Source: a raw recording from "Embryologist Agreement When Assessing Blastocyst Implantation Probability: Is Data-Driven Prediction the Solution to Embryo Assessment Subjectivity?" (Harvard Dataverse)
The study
Embryologists and a computer model graded the videos for implantation probability, and three embryologists also gave morphology scores. Grades and outcome for this embryo are not given. There are no treatment or control groups.

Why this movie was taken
It is one recording of many, collected as material for grading and not chosen for a particular event; it may be uneventful. It shows one living human IVF embryo in a round culture microwell of a time-lapse incubator (EmbryoScope-type, inferred). Grey is label-free transmitted light at one focal plane, with no fluorescent marker; the large ring is the wall of the well. There are 469 frames, about 15.1 min apart (slightly uneven), from 1.3 h to 118.8 h on the instrument's clock (zero not stated; inferred: insemination). Frame 100 = 26.3 h, 200 = 51.4 h, 300 = 76.4 h, 400 = 101.4 h. No stimulus or treatment is recorded; insemination method and culture conditions are unknown. Pixel size is not recorded and there is no scale bar. The compressed video was shrunk from 500 to 360 px, with corner labels blanked, one fixed contrast and no registration. Parts of the embryo outside the focal plane may be unclear. Abrupt whole-field changes of position, focus or brightness are probably from the instrument or dish handling.

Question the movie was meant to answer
How does this embryo change over the recording, when, and what visible features could be used to grade it?

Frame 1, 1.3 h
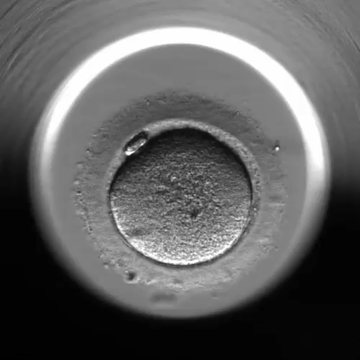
The system is a single human egg at the start of development, probably already carrying a sperm. The egg is sealed inside the zona pellucida, the thick glycoprotein coat whose rough outer edge surrounds it, and it has been stripped of its cumulus cells. Denuding this early suggests sperm injection, though the method is not recorded. Between coat and cell lies a narrow perivitelline space, wider on one side, where a single flattened body sits against the egg; this is most likely the first polar body, discarded with half the chromosomes in meiosis I.

In human zygotes generally, sperm-triggered calcium oscillations restart meiosis, a second polar body is expelled within hours, and two pronuclei form and meet before the first cleavage at about a day. Maternal stores drive the early divisions; the embryonic genome takes over mainly around four to eight cells, before compaction and blastocyst formation. The recording tests whether, when and how evenly this embryo passes those steps.

For now the egg is one round, undivided cell with finely granular cytoplasm and a smooth, intact cortex. It shows no pronuclei and no clear second polar body, as expected if meiosis II is unfinished, so fertilisation cannot yet be confirmed. The small dark central patch may be clustered organelles.

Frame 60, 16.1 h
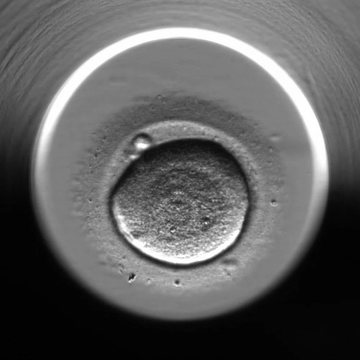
The egg has most likely completed meiosis II and become a zygote. At 3.8 h its cortex looks disturbed directly beneath the first polar body, and by 6.3 h two small bodies lie there, which fits expulsion of a second polar body between about 2 and 6 h. Fragmentation of the first polar body could look similar. The bodies then stay in place, one rounding up by 11 h, while the egg's cortex beside them stays flattened.

The cell also draws away from the zona, mostly by 9 h, widening the perivitelline space on the polar body side. In other mammalian eggs, cortical granule release and cytoskeletal contraction accompany activation; either may contribute here.

From about 13.6 h the central cytoplasm reorganises, and by 16.1 h faint concentric texture surrounds a roundish central area. This is probably pronuclei with organelles gathered around them, at the expected time, but no two outlines can be counted, so normal two-pronuclear fertilisation remains unproven. The cell has not cleaved.

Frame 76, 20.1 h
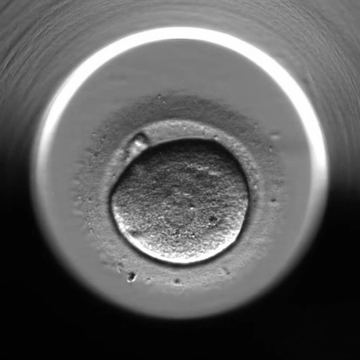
The zygote remains in its long one-cell interphase. In human zygotes generally, the pronuclei replicate their DNA in these hours while microtubules bring them together, so the outside of the cell can look idle. Here the cortex stays smooth and the outline barely alters, with no cleavage furrow.

Inside, the granular cytoplasm keeps rearranging slowly: the concentric texture seen at 16.1 h becomes less distinct by about 18 h, and from about 19.1 h a faint, smoother roundish patch lies just off the cell's centre, holding its place and becoming clearest at 20.1 h. That persistence makes a pronucleus excluding organelles the likelier reading, but it has no clear envelope or nucleoli, so pronuclear number is still unproven. The dark inclusion nearer the cortex persists and is probably a vacuole or organelle cluster.

The larger polar body, round until 17.4 h, looks elongated and irregular by 18.1 h and stays so. It may be deforming or beginning to degenerate, as polar bodies often do, although rotation or focus could contribute.

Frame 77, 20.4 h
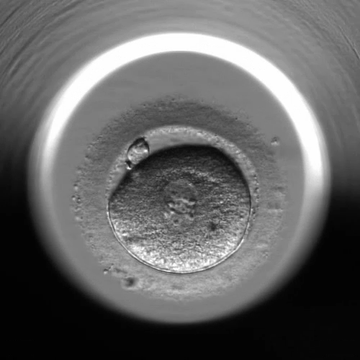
The zygote is still in its one-cell stage, and its nuclear compartment can now be recognised: near the cell centre lies a smooth, rounded area that excludes granular cytoplasm, most likely a pronucleus. Small, distinct bodies cluster along its lower side, probably nucleolar precursors, with a fainter rounded area just beyond them. The best reading is two apposed pronuclei with their nucleolar precursors gathered near the shared boundary, as is common in human zygotes once microtubules have brought the pronuclei together. The second outline is incomplete, so the count remains provisional.

The whole field shifted and refocused between these frames, so the pronuclei probably did not form or move here; they came into the focal plane. The larger polar body now has a sharp, intact oval membrane with a tiny body at its edge, so my earlier suggestion that it was degenerating was probably a focus effect. The cell shows no cleavage furrow, and the pronuclei have evidently not yet broken down for mitosis.

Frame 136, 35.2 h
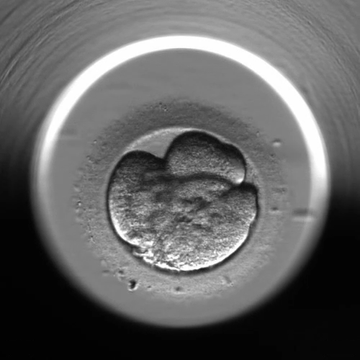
The zygote enters its first mitosis and divides once, and a second round begins only about ten hours later. The pronuclear area loses its small nucleolar bodies by 22.6 h and its outline by 22.9 h while the cortical inclusion stays visible, so the envelopes have probably broken down to let the parental chromosomes share a spindle. The cell elongates at 25.1 h, and by 25.4 h a furrow has split it into two similar blastomeres, one inheriting the inclusion.

The two-cell stage starts turbulently. From about 25.7 h small fragments collect between the cells and the zona, and from about 27.4 to 30.2 h one blastomere forms cell-sized lobes that mimic extra cells. The lobes merge back, and from about 31 to 34.9 h two large, smooth blastomeres are plain again. Cortical contraction and blebbing are the likeliest cause; a division later reversed by fusion cannot be excluded, because no nuclei are resolved.

Between 34.9 and 35.2 h deep clefts open and at least three large parts appear, so the second round of cleavage is under way. The two-cell stage therefore lasted about 9.8 h, close to the 10.4 h mean of blastocysts chosen for transfer in one series (PMC4074839). Timing is not a fault here; fragments and uneven shape probably are.

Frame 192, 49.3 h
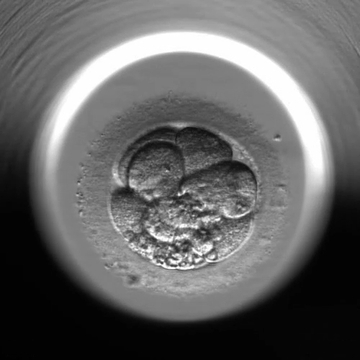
The embryo settles into a long three-cell interphase and then completes another round of cleavage. Three large blastomeres separate by about 36 h and keep their positions and smooth outlines until about 46 h, probably while they copy their DNA. Only one of the first two blastomeres has visibly divided; transferred human blastocysts in one series passed from three to four cells in about 2.4 h on average (PMC4074839), so this pause suggests poor synchrony, unless a fourth cell lies hidden among the fragments.

From 46.5 h the blastomeres change shape and shift. Between 47.0 and 47.5 h one flank cell splits in two, and from 47.8 to 48.5 h a cleft deepens through the uppermost cell until it too is divided. By 49.3 h about six smaller, rounded cells have replaced the large ones, some overlapping. Membranes between cells stay distinct, so compaction has not begun.

Anucleate-looking fragments form a substantial mass on one side. A smooth body there, seen until about 42 h, is later indistinguishable from the granular fragments. They are probably cytoplasm pinched off during the early cleavages, a loss of volume that in other embryos can also carry off chromosomes. Fragmentation and uneven cells would lower a grade, but continued division shows the embryo has not arrested.

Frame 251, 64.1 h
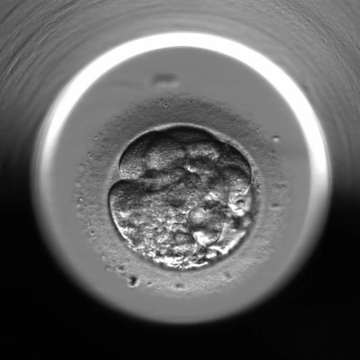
The embryo finishes a cleavage round, pauses, then divides again. By 51.8 h its large cells have given way to roughly seven or eight overlapping blastomeres, and these hold their places through about 57.8 h. This is probably an interphase of DNA copying, at a stage when human embryos generally come to depend on their own genome. A small round bleb or fragment appears in the perivitelline space by 52.5 h and stays there until about 57.8 h. By 59.0 h it has left that spot and a similar body lies farther along the flank, where more pieces then gather, so it probably slid along the space and was not resorbed.

Between 59.0 and 64.1 h the blastomeres shift, and smaller rounded profiles appear among them by 61.6 h. A large flank cell still whole at 61.6 h is replaced by two smaller ones from 62.3 h, and a cleft opens between neighbouring upper cells at that time, so at least some cells have divided. At 64.1 h internal boundaries are harder to trace, while a deep cleft still separates the outer cells. Early adhesion is possible, but overlap and division could look the same, so compaction is not established. Fragments persist, and uneven, fragmented cleavage continues without arrest.

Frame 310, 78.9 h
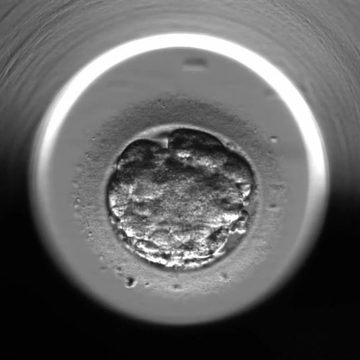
The embryo divides again and then begins compacting into an early morula, though unevenly. Between 65.1 and 65.3 h large outer cells abruptly give way to smaller rounded ones with gaps between them, a burst of division, and the cells are still distinct at 66.6 h. The blurred boundaries at 64.1 h were therefore not lasting adhesion. From about 67.1 h borders fade and by 69.1 h the outline is smooth, a first drawing together, but it is lobed again by 71.6 h, when focus also differs; adhesion may have loosened during further division.

From 73.9 h the central cells form a more continuous mass whose internal borders are hard to trace, and this persists through 78.9 h. In mammalian embryos generally, E-cadherin adhesion and cortical actomyosin tension flatten cells together, preparing outer and inner cells for different fates. Overlap of many small cells could also hide borders.

The outer surface stays restless. From 77.9 h small rounded bodies line the upper edge, and by 78.9 h two bulging cells parted by a sharp notch have taken their place, probably blebbing as an outer cell divided or rearranged. Fragments stay mostly between the cell mass and the zona, apparently left out of the joining cells. Cells can no longer be counted reliably, and no blastocoel is visible.

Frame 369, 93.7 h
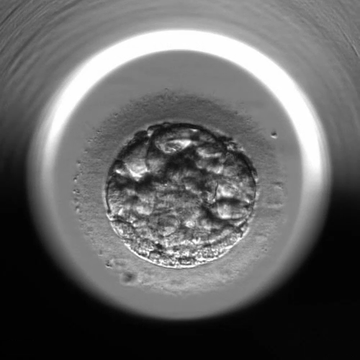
The embryo completes most of its compaction, makes a first attempt at cavitation and loses it, then starts again. By 81.4 h its cells have drawn into a dense mass with a smooth outline and hidden borders, a state that lasts through 83.9 h and so strengthens the earlier compaction reading. One large outer cell still bulges, and fragments lie excluded in a crescent against the zona.

From 86.2 h internal borders and lighter compartments appear, and they enlarge until about 89.4 h while the embryo widens by about 5% and the bulging cell flattens into a broad dome. Then, by 90.2–90.4 h, the compartments are gone, the texture is dense again and the embryo has drawn back from the zona on its upper side. Focus is stable across this change, so early fluid pockets probably leaked or were squeezed out before the outer cells had sealed well.

The embryo regains its width by about 91.4 h, and by 93.7 h it almost fills the zona, pressing the fragments into a thin layer, with several clear areas among its cells. In mammalian embryos generally, outer cells seal with tight junctions and pump sodium inward, drawing in water. These clear areas are probably renewed fluid pockets, though vacuoles could mimic them; no single blastocoel or inner cell mass is evident.

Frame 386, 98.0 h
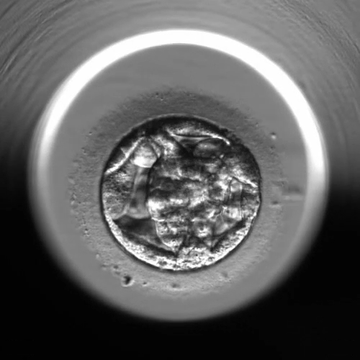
The embryo is cavitating: its outer cells are probably sealing and pumping in fluid, making it an early blastocyst. The strongest evidence is a clear cleft that appears between the outer cells and the central mass at about 95.2 h, widens through 97.2 h, and by 98.0 h reaches toward a second pocket beside the fragment-bearing side. Persistence and growth favour fluid spaces over the vacuoles I allowed at 93.7 h.

In mouse embryos, pumped fluid pries cell contacts apart into small pockets that merge into one blastocoel. Something similar is probable here, because cells are drawn into points where they remain attached across the gaps, and a pocket on the opposite flank becomes less distinct by 98.0 h.

The embryo also grows by about 5% in diameter, mostly after 96.5 h, pressing against the zona. The granular crescent develops angular, cell-like borders, so I probably overstated its fragment content; stretched outer cells may overlie the fragments. The dense central mass may include future inner cell mass, but its fate is unproven.

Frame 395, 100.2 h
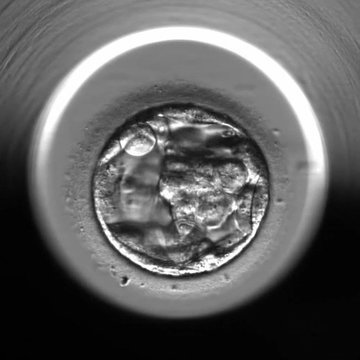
The embryo is now an expanding blastocyst, pumping in fluid faster than it leaks out. It widens by about 10% in roughly two hours, mostly after 98.7 h and without a collapse, so its volume rises by about a third if it stays roughly spherical. The zona thins as the embryo stretches it from inside. Such sustained swelling implies a well-sealed trophectoderm, and it strengthens the blastocoel reading over vacuoles.

The cleft beside the central mass more than doubles in width and, by 100.2 h, opens broadly into the space below it. A pocket on another flank also enlarges, so my suggestion that pockets were merging remains unproven in one plane. Outer cells flatten, while one rounded cell bulges into the cavity; it may be in mitosis or simply less attached.

The central cells draw into a more compact, eccentric cluster, tapering at one point toward the outer layer. This is probably the emerging inner cell mass, though some overlying trophectoderm may be included.

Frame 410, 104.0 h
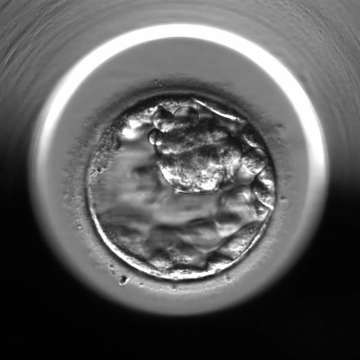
The blastocyst reorganises around one dominant blastocoel, and its inner cell mass becomes distinct. Until 101.5 h fluid pockets flank the central cells; between 101.7 and 102.0 h the mass shifts toward one wall and rounds up, and by 102.2 h the partition and the pocket beyond it are largely gone. This supports pocket merging, probably as stretched cell contacts gave way, though movement out of the plane could contribute. The mass stays compact, as expected when cohesive cells lose tethers on one side.

Expansion is interrupted just after that shift: the embryo holds its width from 101.5 to 102.0 h, narrows by about 5% within the next quarter of an hour, then regrows by 103.2 h. This is probably a brief leak or trophectoderm contraction with quick resealing. By 104.0 h it is about 7–8% wider than at 100.2 h.

Some cells change shape around the same time. The bulging cell flattens into a dome after 100.7 h and a rounded profile is back near that site at 102.0 h; at 101.0–101.2 h another large cell stands rounded near the lower wall. Either could be in mitosis or briefly less attached, and no daughters are resolved. Small rounded bodies beside the mass may be loosely attached cells or fragments. The zona stays unbreached.

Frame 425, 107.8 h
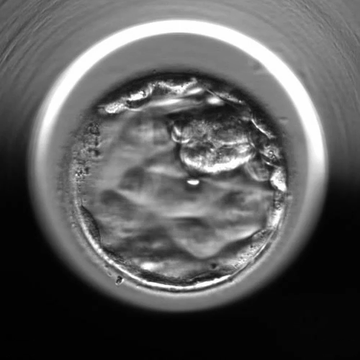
The blastocyst keeps filling and its inner cell mass consolidates. The embryo widens by about 13%, fastest between 105.2 and 106.5 h and with no collapse visible, raising its volume by roughly 40% if it is near-spherical. The trophectoderm therefore appears well sealed again after the brief shrinkage. The zona thins but shows no breach, and the far trophectoderm spreads into broad, thin cells with angular outlines.

From 105.7 h, a fluid-filled gap opens between the inner cell mass and part of the wall it had settled against, so that broad contact was only temporary. The mass stays anchored on one flank and becomes smaller and rounder in profile. Cohesion between its cells, with stretching of the wall away from them, probably drives this, though tilting could contribute.

A few rounded cells or fragments remain on the mass. At its lower edge a bulge at 105.7 h is followed by a small separate body by 106.5 h, perhaps a shed fragment or dying cell; it persists, smaller, at 107.8 h.

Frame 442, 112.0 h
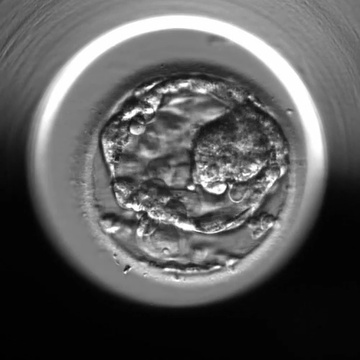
The blastocyst collapses after a long expansion, losing probably more than half its volume. It widens by about another 10% until 111.3 h, with the inner cell mass compact and anchored on one flank. It is still fully expanded at 111.5 h, yet by 111.8 h the trophectoderm has pulled away from much of the zona, so the loss takes no more than about 15 minutes. Fluid probably escaped through failed cell junctions, with actomyosin contraction and the stretched zona's recoil helping to drive it out. The zona shrinks too and shows no hatching gap.

Trophectoderm cells shorten and thicken into a granular, folded layer, while the inner cell mass stays cohesive and looks broader as its wall contracts. A reduced blastocoel remains at 112.0 h. Cell fragments and a pale mass now lie outside the trophectoderm, supporting earlier exclusion of fragments. Rounded cells protrude from the opposite wall from about 110.5 h and small bodies gather below the mass from about 111 h; whether they weakened the seal is a guess.

Such collapses are often reversible, though a meta-analysis links them with lower ongoing pregnancy and euploidy rates while finding no significant difference in live birth (PMC10546075); re-expansion would argue against degeneration.

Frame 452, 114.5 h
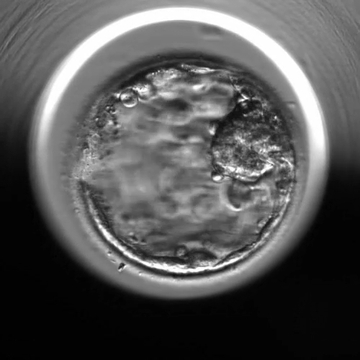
The blastocyst recovers from its collapse: the trophectoderm has resealed and is pumping fluid inward again, which argues against degeneration. Recovery is fastest at first, with the outer layer back near the zona by 112.5 h and lining it almost completely by 112.8 h. The embryo then stretches the zona, widening about 15% from 112.5 to 114.5 h without another visible collapse, roughly a 50% volume gain if near-spherical. Sodium pumping with water following, through tight-junctioned cells, is the probable driver.

Folded trophectoderm thins as it spreads, and the excluded fragments and pale mass lose their outlines, probably squashed against the zona. The inner cell mass stays cohesive and anchored on its flank, its profile shrinking as the cavity grows. Rounded bodies persist at its edge, and a larger one is clear at 114.5 h; loose cells or blebs are possible.

Opposite the mass, granular cells lie where the sharp border breaks off. This could be early zona breaching, but focus or local thickness could mimic it, so hatching is unproven.

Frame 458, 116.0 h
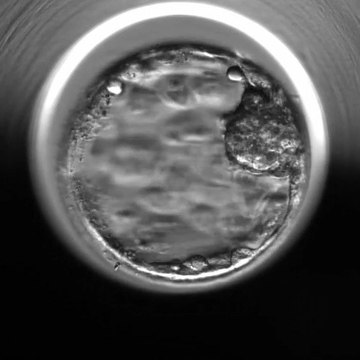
The blastocyst keeps expanding, so its trophectoderm has held a seal since the collapse while ion pumping continues to draw in water. It widens steadily by about 8%, roughly a quarter more volume if near-spherical, with no visible setback, and the zona is now a very thin rim.

The inner cell mass stays compact on its flank and is carried outward with the wall. From about 115.3 h fine, taut borders run between its lower edge and the wall, probably trophectoderm cells stretched over the junction. The large rounded body seen there at 114.5 h is gone by then, so it was probably a transient bleb or passed out of focus. Small bodies at the mass's cavity-facing edge linger until 115.8 h but are unclear at 116.0 h, when a smooth sphere sits above the mass; whether it was shed is a guess. Along the lower wall, a rounded cluster spreads into low, domed cells.

Nothing protrudes where the border was broken, weakening my early-breaching suggestion.

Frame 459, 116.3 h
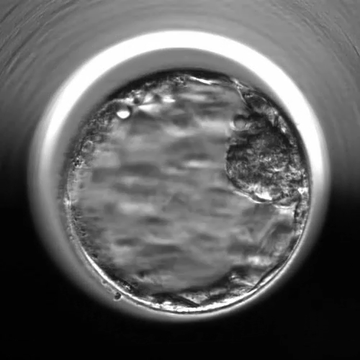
The blastocyst holds its expansion: its trophectoderm still lines the very thin zona all round, and its width changes by no more than about 2%, too little to call growth. Pumping therefore at least balances leakage, with no collapse and no cells protruding through the zona.

The whole field jumps and refocuses between these frames, so most differences inside the embryo probably reflect a new optical slice. The low, domed trophectoderm cells of the lower wall now appear as dark, flattened profiles, and the taut borders below the inner cell mass are less distinct; neither shows that cells changed shape. The inner cell mass stays compact and anchored on the same flank, with a thin strand linking its upper shoulder to the wall, probably stretched trophectoderm.

A smooth sphere now sits against the mass's upper cavity edge, closer than the one at 116.0 h. It could be that body shifting, or another bleb or loose cell coming into focus, so shedding remains unproven.

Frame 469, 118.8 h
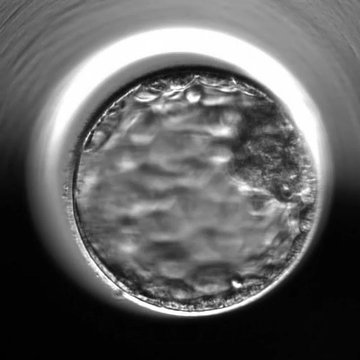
The blastocyst ends the recording fully expanded and nearly at a plateau: it gains only about 1–2% in width over 2.5 h, so trophectoderm pumping now little more than balances leakage and the stretched zona's resistance. It neither collapses nor visibly hatches.

The inner cell mass stays anchored on its flank, but from about 117.5 h its cavity edge softens and its profile extends up the wall. Tilt or focus drift probably explains much of this; flattening of the mass is possible. The sphere on its shoulder fades by 117.0 h, leaving shedding unresolved. Trophectoderm cells on the upper wall appear as low domes from 116.8 h. Small refractile bodies beside that wall and, from 118.0 h, the lower wall could be loose cells, blebs or debris.

For grading, full expansion, a cohesive inner cell mass and continuous trophectoderm are favourable, whereas irregular early cleavage, fragmentation and the collapse count against it. None establishes chromosomal normality or implantation.

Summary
A fertilised human egg divides without growing, at first on maternal stores. Its cells then adhere, and the outer ones form a sealed, ion-pumping epithelium, the trophectoderm, around an inner cell mass. This embryo probably released its second polar body at about 2–6 h; two pronuclei were likely but not proven at 20.4 h and had vanished by 22.9 h. It cleaved by 25.4 h and stayed at two cells for almost ten hours, despite lobing that mimicked extra cells at about 27–30 h. Three large cells followed from about 35.2 h and divided at about 47–49 h. Fragments accumulated while division continued, to roughly seven or eight cells by 51.8 h. Compaction was partial from about 73.9 h and strongest at 81.4–83.9 h. Probable early fluid pockets grew until 89.4 h and were lost by about 90.4 h. Fluid spaces were convincing from about 95.2 h, and one blastocoel dominated by 102.2–104.0 h. The blastocyst collapsed between 111.5 and 111.8 h, relined its zona about an hour later and re-expanded. At 118.8 h it was about 1.5 times as wide as at 98.0 h, with an extremely thin zona and no visible hatching.

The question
The movie answers this partly. Stage order and approximate timing are clear: one cell (1.3 h), first cleavage (25.4 h), second round (35.2 h), lasting cavitation (98.0 h), collapse (111.8 h) and full expansion (118.8 h). Usable grading features are cleavage timing and synchrony, uneven cells, fragmentation, compaction, blastocyst expansion, inner cell mass cohesion, trophectoderm continuity and collapse with recovery. Full expansion and a distinct inner cell mass, best seen at 104.0–116.0 h, are favourable, and the two-cell stage was of ordinary length; the long three-cell stage, fragments and collapse are not favourable. One focal plane leaves pronuclear number, exact cell counts and trophectoderm cell number uncertain, and the inner cell mass edge is soft in the last frame. Without this embryo's grades or outcome, the movie cannot show which features predict implantation.

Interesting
First, a fragmented two-cell stage with transient lobes and then a long three-cell stage preceded a well-expanded blastocyst, and at 112.0 h fragments and a pale mass lay outside the trophectoderm. The embryo may have excluded abnormal material. Exclusion is fairly certain; chromosomal correction is a guess. Live chromosome imaging in donated embryos, plus sequencing of excluded material and retained cells, could test it.

Second, the collapse took no more than about 15 minutes, yet resealing began promptly, and smaller setbacks came at about 90 h and 102.2 h. Junctions may have failed locally under pressure, or the trophectoderm may have contracted actively. The events are visible, their causes unknown. Pressure measurement, permeability dyes and myosin inhibition in mouse or donated human blastocysts could separate these.

Third, the inner cell mass shifted and rounded up as fluid pockets merged at about 102 h, just before a brief shrinkage, then partly detached from its wall after 105.7 h. Tether release may help position it, but tilt could contribute, so confidence is moderate. Three-dimensional membrane imaging with laser cutting of tethers could test this.

